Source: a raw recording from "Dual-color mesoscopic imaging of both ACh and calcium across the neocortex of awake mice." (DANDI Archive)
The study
The authors image acetylcholine (ACh) and calcium together across the dorsal neocortex of awake mice, head-fixed and free to run on a wheel, while recording wheel speed, pupil and face. Sessions are spontaneous, with drifting gratings, or with air puffs.

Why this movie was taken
It is one excerpt of many, from a grating session, and was not chosen for what it shows. Adult C57BL/6J, sensors delivered by neonatal virus; widefield through the intact skull, single cells not resolved. Left panel: ACh3.0 (extracellular ACh), -0.7 to +1.3% dF/F. Right panel: simultaneous jRCaMP1b (neuronal calcium), -1.1 to +3.5%. Brighter is higher. Both hemispheres, anterior up, possibly rotated or mirrored; midline and surroundings masked. Haemodynamically corrected, filtered and smoothed; 0 to 59.7 s, 200 frames, about 0.3 s each (three 10 Hz frames averaged). No spatial scale. Gratings (20 degrees, 2 Hz), about 2 s each, start at 3.9 s (10% contrast), 10.9 (50%), 17.9 (100%), 25.0 (50%), 32.0 (100%), 39.0 (2%), 46.1 (50%) and 53.1 s (100%); the screen side is not given. Wheel speed is 0 throughout. Pupil area is 53-82% of session median until 36 s, then 82-106%.

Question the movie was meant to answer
How do ACh and calcium signals vary over space and time across the cortex, and do they relate to the gratings, their contrast or behavioural state?

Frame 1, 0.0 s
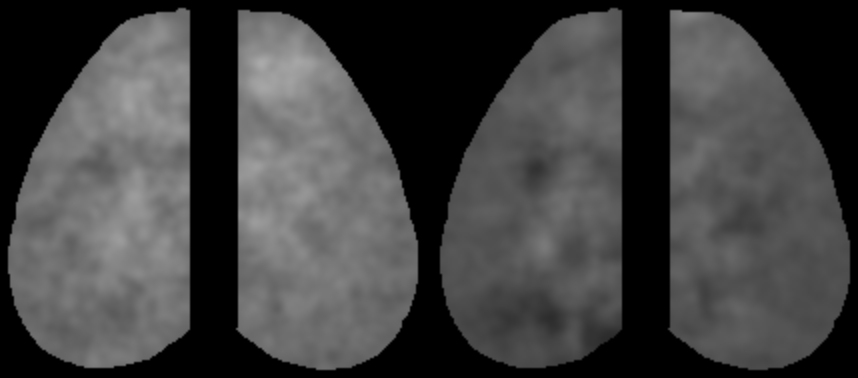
The dorsal neocortex of an awake mouse is filmed here, from frontal and motor areas anteriorly, through somatosensory cortex, to visual and retrosplenial areas posteriorly. Cholinergic neurons of the basal forebrain send branching axons throughout this sheet. ACh3.0, on cell membranes, reports the ACh they release into the extracellular space, while jRCaMP1b reports calcium entering active neurons, with each point pooling many cell bodies and processes. In other work, ACh rises with arousal, locomotion and facial movement, and acts through muscarinic and nicotinic receptors to shift cortical excitability. Gratings instead drive the retina, thalamus and visual cortex, so the experiment can separate a local, contrast-dependent sensory response from a broad state signal.

No grating has appeared yet, and the still wheel and small pupil suggest quiet wakefulness at low arousal. ACh is moderate and nearly even across both hemispheres, slightly higher in frontal and medial cortex; its fine mottling is probably mostly noise. Calcium is low on its scale, with no strong focus of activity. It is lowest in posterior cortex of one hemisphere, around visual areas, and at a small spot further forward, while the other hemisphere is more even. This asymmetry precedes any stimulus, so it probably reflects spontaneous fluctuation, though the small spot could be a vessel residue.

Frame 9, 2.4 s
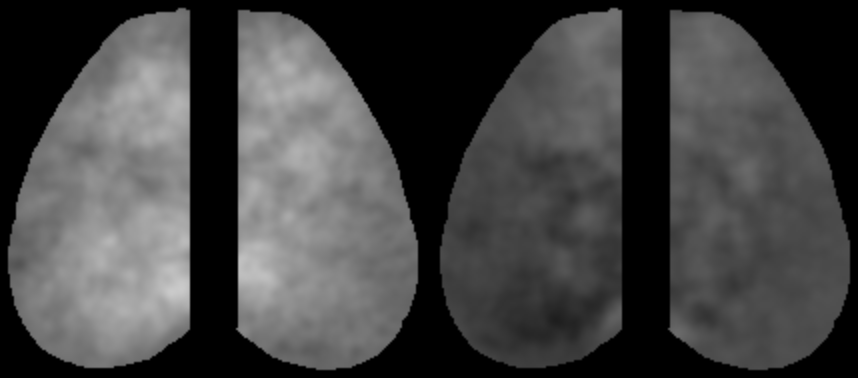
Cortical ACh and neuronal calcium surge together before any grating has appeared. Calcium first sinks, reaching the scale floor in parts of posterior and medial cortex at 0.6 s, and ACh sinks medially from 0.9 to 1.5 s. Calcium is already rising broadly at 1.5 s while ACh is still low. At 1.8 s both jump in both hemispheres: ACh along frontal to posterior medial cortex, calcium close to its ceiling in central and posterior medial cortex. The mirror symmetry and still wheel suggest a brief arousal event, perhaps a facial twitch, which often accompanies phasic cortical ACh in other work (PMC13251989). Basal forebrain axons and cortical neurons would both be recruited, with calcium slightly ahead, so ACh probably did not start the neuronal rise.

The two signals part as they fall. Calcium loses about two thirds within 0.3 s and is at or below baseline by 2.4 s, lowest posteriorly in one hemisphere. ACh keeps about half its peak at 2.4 s, having been strongest in posterior medial, probably retrosplenial, cortex at 2.1 s. jRCaMP1b normally takes about 0.5 s to half-decay in visual cortex (PMC4846379), so filtering, movement or blood-volume residue probably sharpened the calcium fall.

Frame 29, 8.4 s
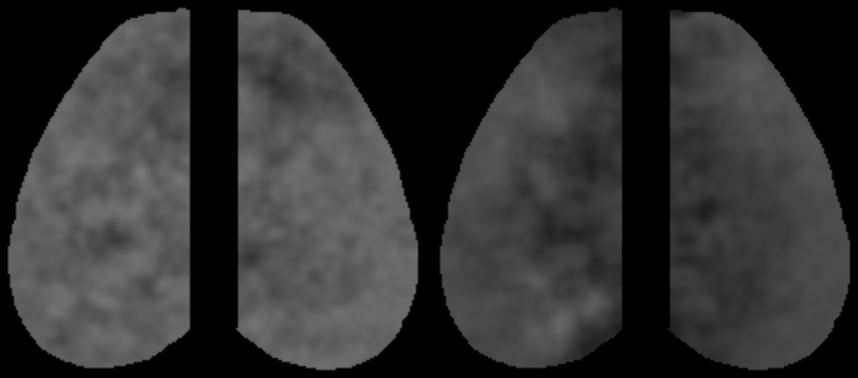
The cortex shows no clear local response to the first, 10% grating (3.9 to about 5.9 s). A second, smaller joint burst comes at 3.0 s, with calcium highest in posterior medial cortex of both hemispheres, so the raised calcium still seen there at 3.3 s precedes onset and is spontaneous. At 4.5 s calcium is low in posterior medial cortex and no visual focus emerges by 5.4 s. ACh rises modestly and broadly at 4.8 s with almost no calcium. Weak contrast and low arousal could keep a visual response below background, but one trial cannot tell.

ACh then sinks slightly in medial cortex at 6.3 s and rises again at 7.2 to 7.5 s, strongest in central and posterior medial cortex, before returning to a moderate level by 8.1 to 8.4 s. A large ACh surge preceded any grating, so this is probably another burst of basal forebrain release, although an offset-related effect remains possible. Unlike the earlier joint surge, this one leaves medial calcium slightly below baseline, and calcium falls further as it ends. ACh release and local neuronal activity are therefore not rigidly coupled. At 6.3 s both sensors dip at the same frontal spot, which could be shared suppression or residual blood-volume signal.

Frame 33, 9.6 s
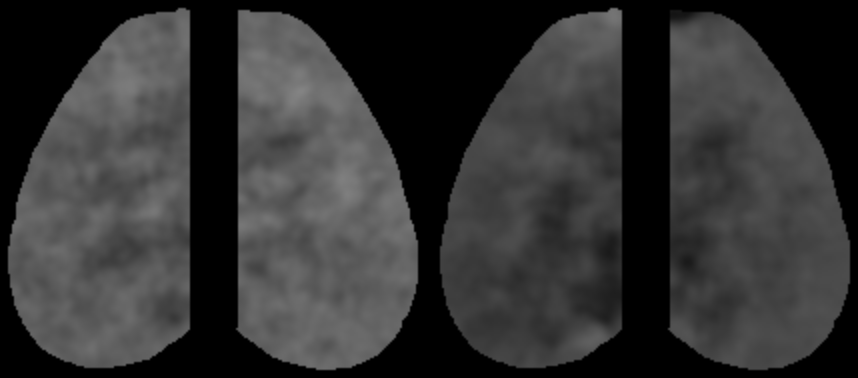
Cortical ACh surges again with no grating on screen, about 2.8 s after the first one ended and before the second. It jumps within one frame at 8.7 s across both hemispheres, highest along medial frontal to parietal cortex and weakest at the posterior edge, then fades to its starting level by 9.6 s. The 7.5 s rise was weaker in frontal cortex, and the posterior medial share is smaller here than before, so the basal forebrain probably does not release ACh in one fixed pattern; different groups of its axons may dominate each time.

This time neurons are active too: calcium rises at 8.7 s in medial cortex of both hemispheres and in posterior cortex of one, but has largely dropped by 9.0 s while ACh stays raised. Some ACh surges are thus matched by calcium and others, such as that at 7.5 s, are not. A brief arousal or facial movement could drive both. However, the calcium signal falls faster than jRCaMP1b should allow (half-decay about 0.5 s in visual cortex, PMC4846379), so filtering, blood-volume or motion residue remains possible.

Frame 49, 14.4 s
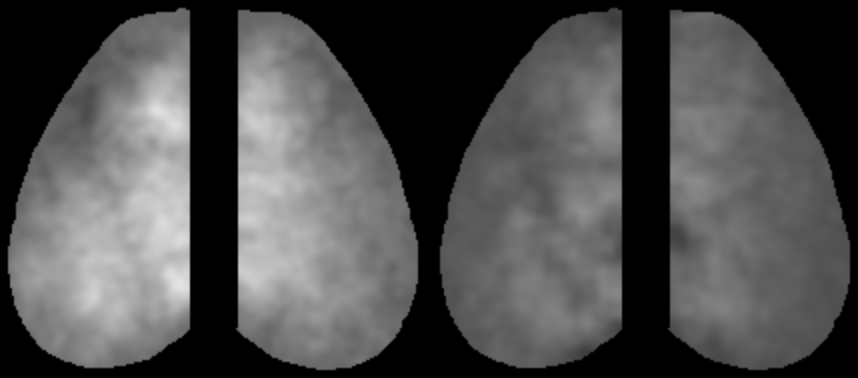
The cortex releases another large wave of ACh at 14.1 to 14.4 s, about 1.2 to 1.5 s after the 50% grating (10.9 to about 12.9 s) ended. ACh already dips medially at 10.2 s, stays moderate during the grating, sinks around offset, and by 13.5 s is very low in central and medial cortex of both hemispheres. It then surges along medial cortex and into posterior cortex of one hemisphere, while lateral frontal cortex joins little. The first grating was followed by a similar dip and surge at nearly the same delay, which strengthens the offset idea slightly. The surges at 1.8 and 8.7 s do not fit it, so spontaneous basal forebrain bursts remain likelier. Temporal filtering could deepen the preceding dip.

Raising contrast to 50% brings no clear visual calcium focus: at 11.1 s one hemisphere brightens only faintly in lateral cortex. Calcium begins to rise in medial frontal and central cortex at 13.8 s, before ACh recovers, and peaks in central and posterior medial cortex at 14.1 s, one frame before the ACh peak. The two signals therefore share this event, with calcium leading by about 0.3 s, and the rise in neuronal activity probably did not need the ACh wave.

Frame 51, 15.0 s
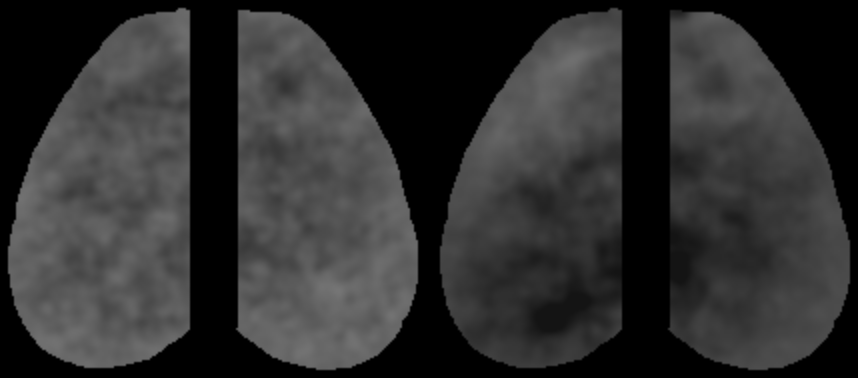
The cortex ends its ACh surge abruptly: most of the excess is gone within one frame, and by 15.0 s ACh is moderate and nearly even, with no medial ridge left. Basal forebrain axons have probably stopped their burst, while acetylcholinesterase, known to break down ACh rapidly, clears what remains. However, an earlier version of this sensor decayed too slowly to follow release faster than about 1 Hz (PMC10272411), so temporal filtering or residual blood-volume signal may have sharpened this fall.

Neuronal calcium falls too, but more locally and for longer. It drops first in posterior medial, probably retrosplenial, cortex on both sides, then deepens across posterior cortex by 15.0 s, lowest near the visual areas of one hemisphere, while lateral frontal cortex is spared or slightly raised. Posterior signals on that side swing about twice as far as on the other in either direction, also in other recordings of this mouse, so the quiet phase is probably bilateral and only looks lopsided. A similar drop followed the 1.8 s surge before any grating, so a spontaneous quiet phase is likelier than an offset response. ACh-driven inhibition is possible, but a shared rhythm, filter rebound or blood-volume residue could also produce this order.

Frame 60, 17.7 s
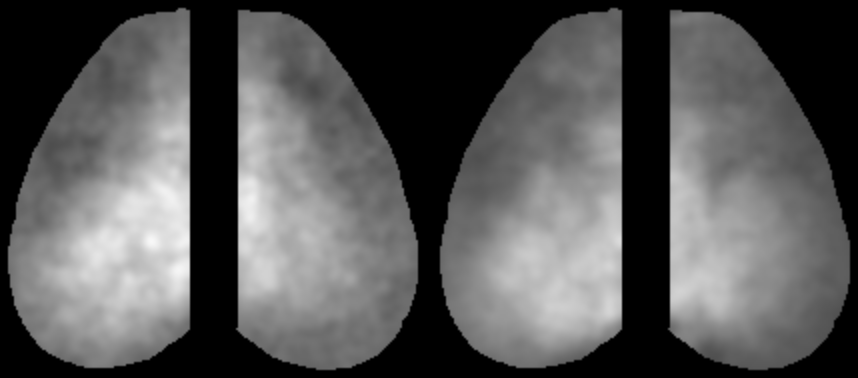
The cortex releases a large ACh wave at 17.7 s, just before the 100% grating (17.9 s), so the stimulus cannot readily explain it. ACh stays moderate from 15.0 to 17.4 s, with medial dips, the deepest at 17.1 s, then within one frame floods medial cortex on both sides and spreads laterally into posterior cortex of one hemisphere, while lateral frontal cortex is largely spared. In posterior medial cortex it nearly equals the 1.8 s surge. At nearly 5 s after the last offset, this surge further weakens the offset idea.

Neuronal calcium recovers from its posterior low, rises briefly in posterior medial cortex at 16.2 s and falls back by 16.8 s. It is already climbing in posterior and medial cortex at 17.4 s, before ACh, then jumps with a very similar footprint to its highest level since 1.8 s. As at 1.8 and 14.1 s, the two rise almost together with calcium slightly ahead, suggesting one arousal-like event recruits both basal forebrain axons and cortical neurons; ACh probably did not start the calcium rise. Shared motion or blood-volume residue could also align the maps.

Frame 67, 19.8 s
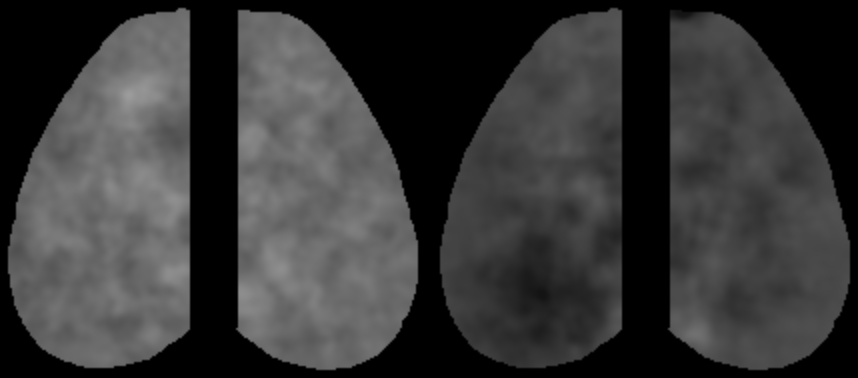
The visual cortex of one hemisphere shows the best candidate visual response so far. Calcium falls elsewhere in the first 0.7 s of the 100% grating, reaching a deep medial low on both sides at 18.3 s, but stays near baseline around the visual areas of this hemisphere. By 19.2 s, about 1.3 s into the grating, calcium there is the highest in cortex, about 1.7 times the central level, whereas the same area was nearly level with central cortex in the surge at 17.7 s. This side's posterior signals always swing about twice as far as the other's, but the focus exceeds that imbalance. The peak is late for direct drive and coincides with a broader rise, so a spontaneous wave could contribute. It gives way to a low by 19.8 s, with the grating still on.

ACh outlasts calcium in posterior cortex at 18.0 s, falls, then surges again by 19.2 s, now strong in medial frontal cortex of both hemispheres, before becoming nearly even. This frontal weighting supports varying recruitment of basal forebrain axons. With ACh peaking frontally and calcium posteriorly, one shared artefact cannot easily explain both maps. The small posterior-edge calcium spot at 18.6 and 19.5 s is probably vessel or motion residue.

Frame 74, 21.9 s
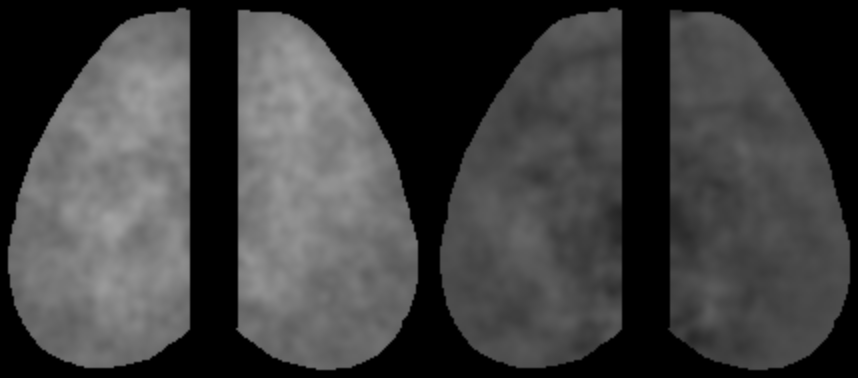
Posterior cortex goes quiet around the end of the 100% grating (about 19.9 s). The calcium low begins at 19.8 s and by 20.1 s reaches the scale floor around the visual areas of one hemisphere, hiding its true depth, before partly recovering. The other hemisphere dips too, in proportion to its smaller posterior signals, so the quiet phase is probably bilateral rather than confined to the side with the possible visual response. It follows a surge by under 1 s, as the lows at 2.7 and 15.0 s did, so a post-surge dip or filter rebound is likelier than visual suppression. ACh also sinks in the same region and stays low at 20.4 s, and stimulus-evoked blood volume could darken both sensors.

The cortex then enters its largest joint surge since 1.8 s. At 21.3 s ACh rises across both hemispheres, strongest along frontal to posterior medial cortex, and calcium rises strongly in central and posterior medial cortex, preceded at 21.0 s by a small medial rise. Calcium falls by 21.6 s while ACh decays more slowly.

A dip and surge about 1.5 s after offset has now followed all three gratings, so an offset-linked effect stays open. Frequent surges at other times still make coincidence possible.

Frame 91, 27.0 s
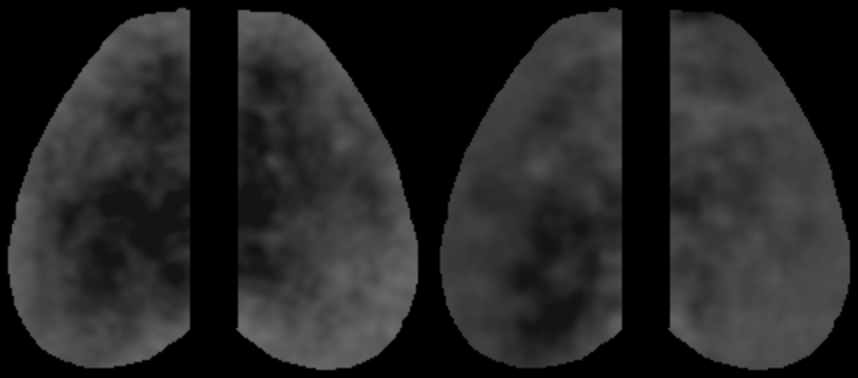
The cortex swings from a joint burst to its deepest low so far while the 50% grating (25.0 to 27.0 s) is still on. ACh dips medially at 22.8 to 23.1 s with no grating, recovers, and dips again at 25.2 s. Calcium then rises in frontal and lateral cortex at 25.5 s, and at 25.8 s, about 0.8 s after onset, basal forebrain axons probably release a broad bilateral burst from medial frontal to posterior medial cortex. Calcium is raised with it across medial and posterior cortex, without a distinct visual focus, and both have largely fallen by 26.1 s.

Neuronal calcium then collapses at 26.4 to 26.7 s, reaching the floor in central and posterior cortex, widest in one hemisphere but present in both. It starts before the grating ends, so it is not an offset response. By 27.0 s it is recovering, and ACh has sunk to its lowest level so far, at the floor in central medial cortex of both hemispheres, while the lateral edges change less. ACh thus follows the neuronal fall by about 0.3 s and did not start it. A rebound after the burst, exaggerated by filtering, or delayed blood-volume residue could contribute, although the two lows have different footprints.

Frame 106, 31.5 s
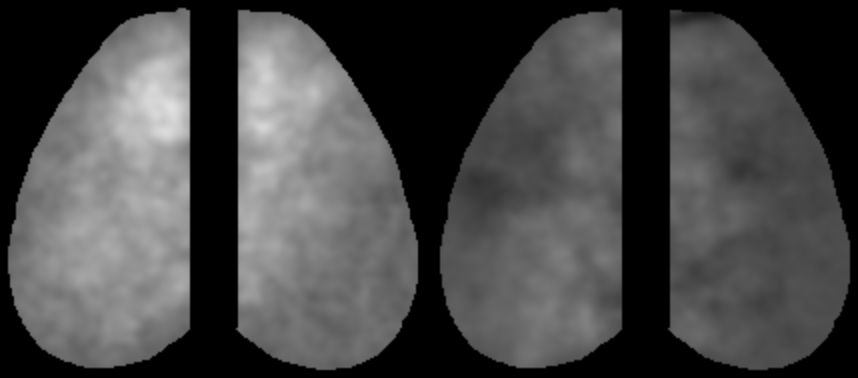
Basal forebrain axons probably keep ACh release low while cortical neurons fire two bursts without it, all with no grating on screen. ACh is only moderate at 28.5 s, when the earlier offset pattern predicted a surge, so this fourth trial weakens an offset-linked effect. Otherwise it stays very low in posterior and central medial cortex of both hemispheres, touching the scale floor at 28.8 to 29.4 s and most widely at 30.0 s.

Neuronal calcium rises broadly from 27.6 s and peaks at 27.9 s in posterior medial cortex, more in one hemisphere. At 29.7 s it rises much more sharply, to about 2% beside the posterior midline on both sides, probably in retrosplenial cortex, and is gone by 30.0 s. These are the clearest cases so far of neuronal activity without ACh release, and with little response in visual areas. Blood drawn in by active neurons could also darken ACh3.0 and deepen its low.

ACh recovers by 30.6 s and bursts at 31.5 s, just before the 100% grating (32.0 s), high almost everywhere and strongest in medial frontal cortex. Calcium is only modestly raised then, and low laterally in one hemisphere, so frontal ACh release brings no strong matching neuronal activity.

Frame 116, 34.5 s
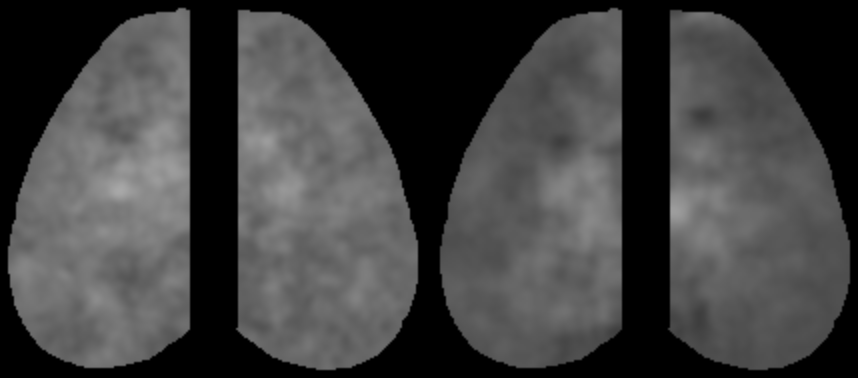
The cortex leaves its frontal ACh burst for a shared trough as the 100% grating begins (32.0 s), then rebounds, with no focal visual response. By 32.1 s ACh is low in central medial cortex of both hemispheres, more deeply on one side at 32.4 s, and has recovered by 32.7 s. Calcium falls too, first in posterior medial cortex, then further forward at 32.4 s as posterior cortex partly recovers. The fall begins at 31.8 s, before onset, so it is probably the rebound of the preceding burst rather than visual suppression, although filtering or shared blood-volume residue could deepen it.

At 32.7 s, about 0.7 s into the grating, calcium rises along the whole medial cortex of both hemispheres, frontal to posterior, and again at 33.3 s, with only slight ACh rises. This midline pattern is not centred on the visual areas, and posterior medial cortex is relatively low at 33.0 s, so the posterior focus seen 1.3 s into the first 100% grating does not recur. Visual areas do not quieten strongly around offset either. By 34.5 s calcium rises in central medial cortex on both sides with a small ACh rise nearby, suggesting a modest shared fluctuation outside visual cortex.

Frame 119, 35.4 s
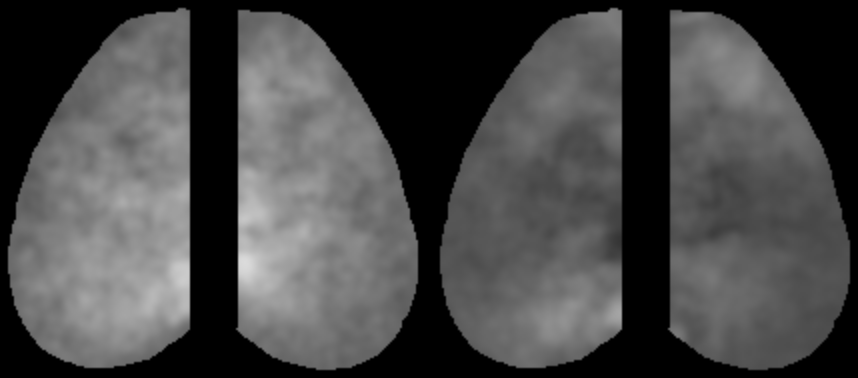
The cortex enters a very strong joint activation, rivalling or exceeding the one at 1.8 s, probably a brief arousal event that recruits basal forebrain axons and cortical neurons together. By 34.8 s, both signals reach the scale ceiling in both hemispheres: ACh along medial frontal to parietal cortex, calcium further back in central and posterior medial cortex and more extensive in one hemisphere. The modest rise at 34.5 s now looks like the start of this event, not a separate fluctuation. In another recording of this mouse, an air puff to the back raises ACh and calcium with closely similar maps, which supports an arousal-type event.

Calcium falls sharply by 35.1 s, lingering in posterior cortex of one hemisphere, and is near baseline centrally by 35.4 s. ACh outlasts it, retreating to posterior medial, probably retrosplenial, cortex. The differing footprints argue against a single shared artefact, though movement or filtering could exaggerate the abruptness.

The surge comes about 0.8 s after grating offset, sooner than the earlier 1.5 s delay, so a fixed offset response looks less likely. The pupil range rises after 36 s, which fits arousal, since cholinergic axon activity precedes pupil dilation in other work (PMC5105162).

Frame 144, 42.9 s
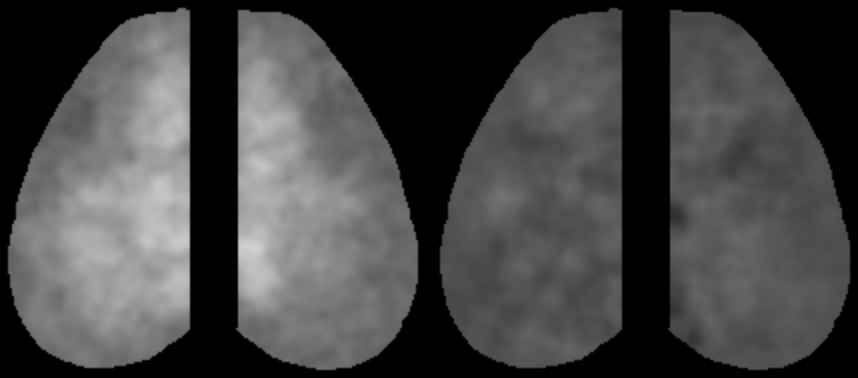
The cortex settles into a quieter phase after the joint activation, even though the pupil is now larger. ACh makes one small rebound at 36.0 s, with calcium raised beside the posterior midline, and by 36.6 s ACh is moderate and nearly even, with a patch of raised calcium left in frontal cortex of one hemisphere. ACh then varies only slightly and no burst occurs until 42.9 s, the longest such gap so far, so the larger pupil brings neither a sustained rise nor more frequent release.

Neuronal calcium sinks in posterior medial cortex of both hemispheres by 37.8 s, before the 2% grating (39.0 to about 41.0 s). At 40.5 s the low extends through medial and frontal cortex, with no visual focus, as expected for such weak contrast, and calcium stays low until 42.6 s. A low lasting several seconds probably reflects reduced spontaneous activity, though blood volume could contribute.

At 42.9 s basal forebrain axons probably release another bilateral burst, from medial frontal to posterior medial cortex, while calcium recovers only to slightly above baseline. Coming about 1.9 s after a barely visible grating, it makes a fixed offset response less likely still, and it is another ACh burst with little neuronal counterpart.

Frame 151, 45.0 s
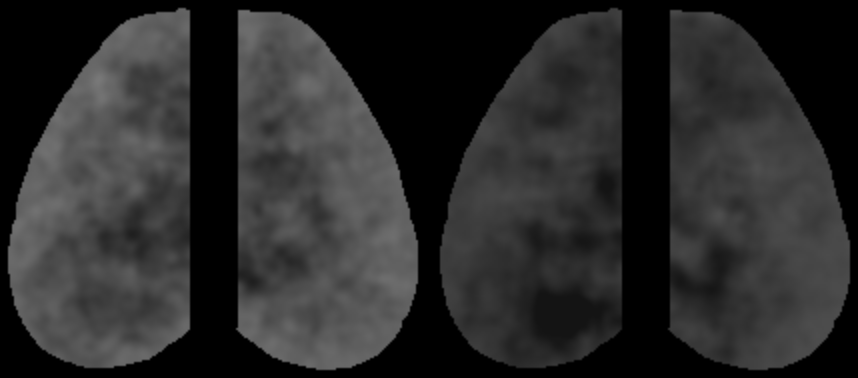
Neurons in posterior cortex go quiet for more than a second with no grating on screen, most visibly around the visual areas of one hemisphere. Calcium first falls beside the posterior midline on both sides by 43.5 to 43.8 s, recovers briefly at 44.1 s, then sinks again and spreads laterally in one hemisphere, reaching the scale floor by 44.7 s. The other hemisphere's posterior cortex dips less, as its signals usually do, so much of the lopsidedness reflects that fixed difference rather than a one-sided state. This begins over 2 s after a barely visible grating, so the similar posterior lows at 20.1 and 26.7 s need not be visual suppression; they probably reflect spontaneous quiet phases.

Basal forebrain axons probably end their burst by 43.5 s. ACh rises slightly and mainly in frontal cortex at 44.1 s, with the brief calcium recovery, and is otherwise moderate and nearly even while calcium sinks. Residual blood volume is therefore a poor explanation for the calcium low, since haemoglobin should affect ACh3.0 more strongly. Only at 45.0 s does ACh dip, across medial cortex of both hemispheres and mostly forward of the deepest calcium low. Falling ACh thus did not start the quiet phase.

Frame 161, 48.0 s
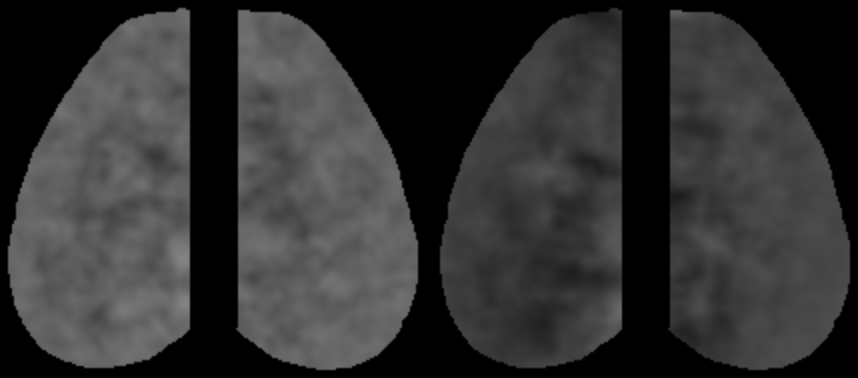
Basal forebrain axons probably release another large bilateral ACh burst, and this time it starts with grating onset (50%, 46.1 s). The posterior quiet phase has already lifted laterally by 45.6 s, while ACh stays low medially until 45.9 s. Both signals rise together at 46.2 s, and by 46.5 s ACh is high from medial frontal to posterior medial cortex, with calcium broadly raised. Posterior cortex of one hemisphere, around the visual areas, joins in, but central cortex on both sides is as active. A visual contribution is therefore possible, but a brief arousal event fits better: the previous 50% grating was also followed by a broad burst, yet later and after a dip. In other work, cholinergic axons in visual cortex gave no response to gratings (PMC11281783).

Calcium has mostly fallen by 47.1 s, leaving a small central focus in one hemisphere, whereas ACh lingers in frontal cortex until 47.4 s. The burst at 34.8 s instead lingered posteriorly, so clearance or release varies regionally. By 48.0 s ACh is moderate and even, while calcium is low again in medial and posterior cortex, more so in one hemisphere, with the grating still on, so visual drive is not sustained.

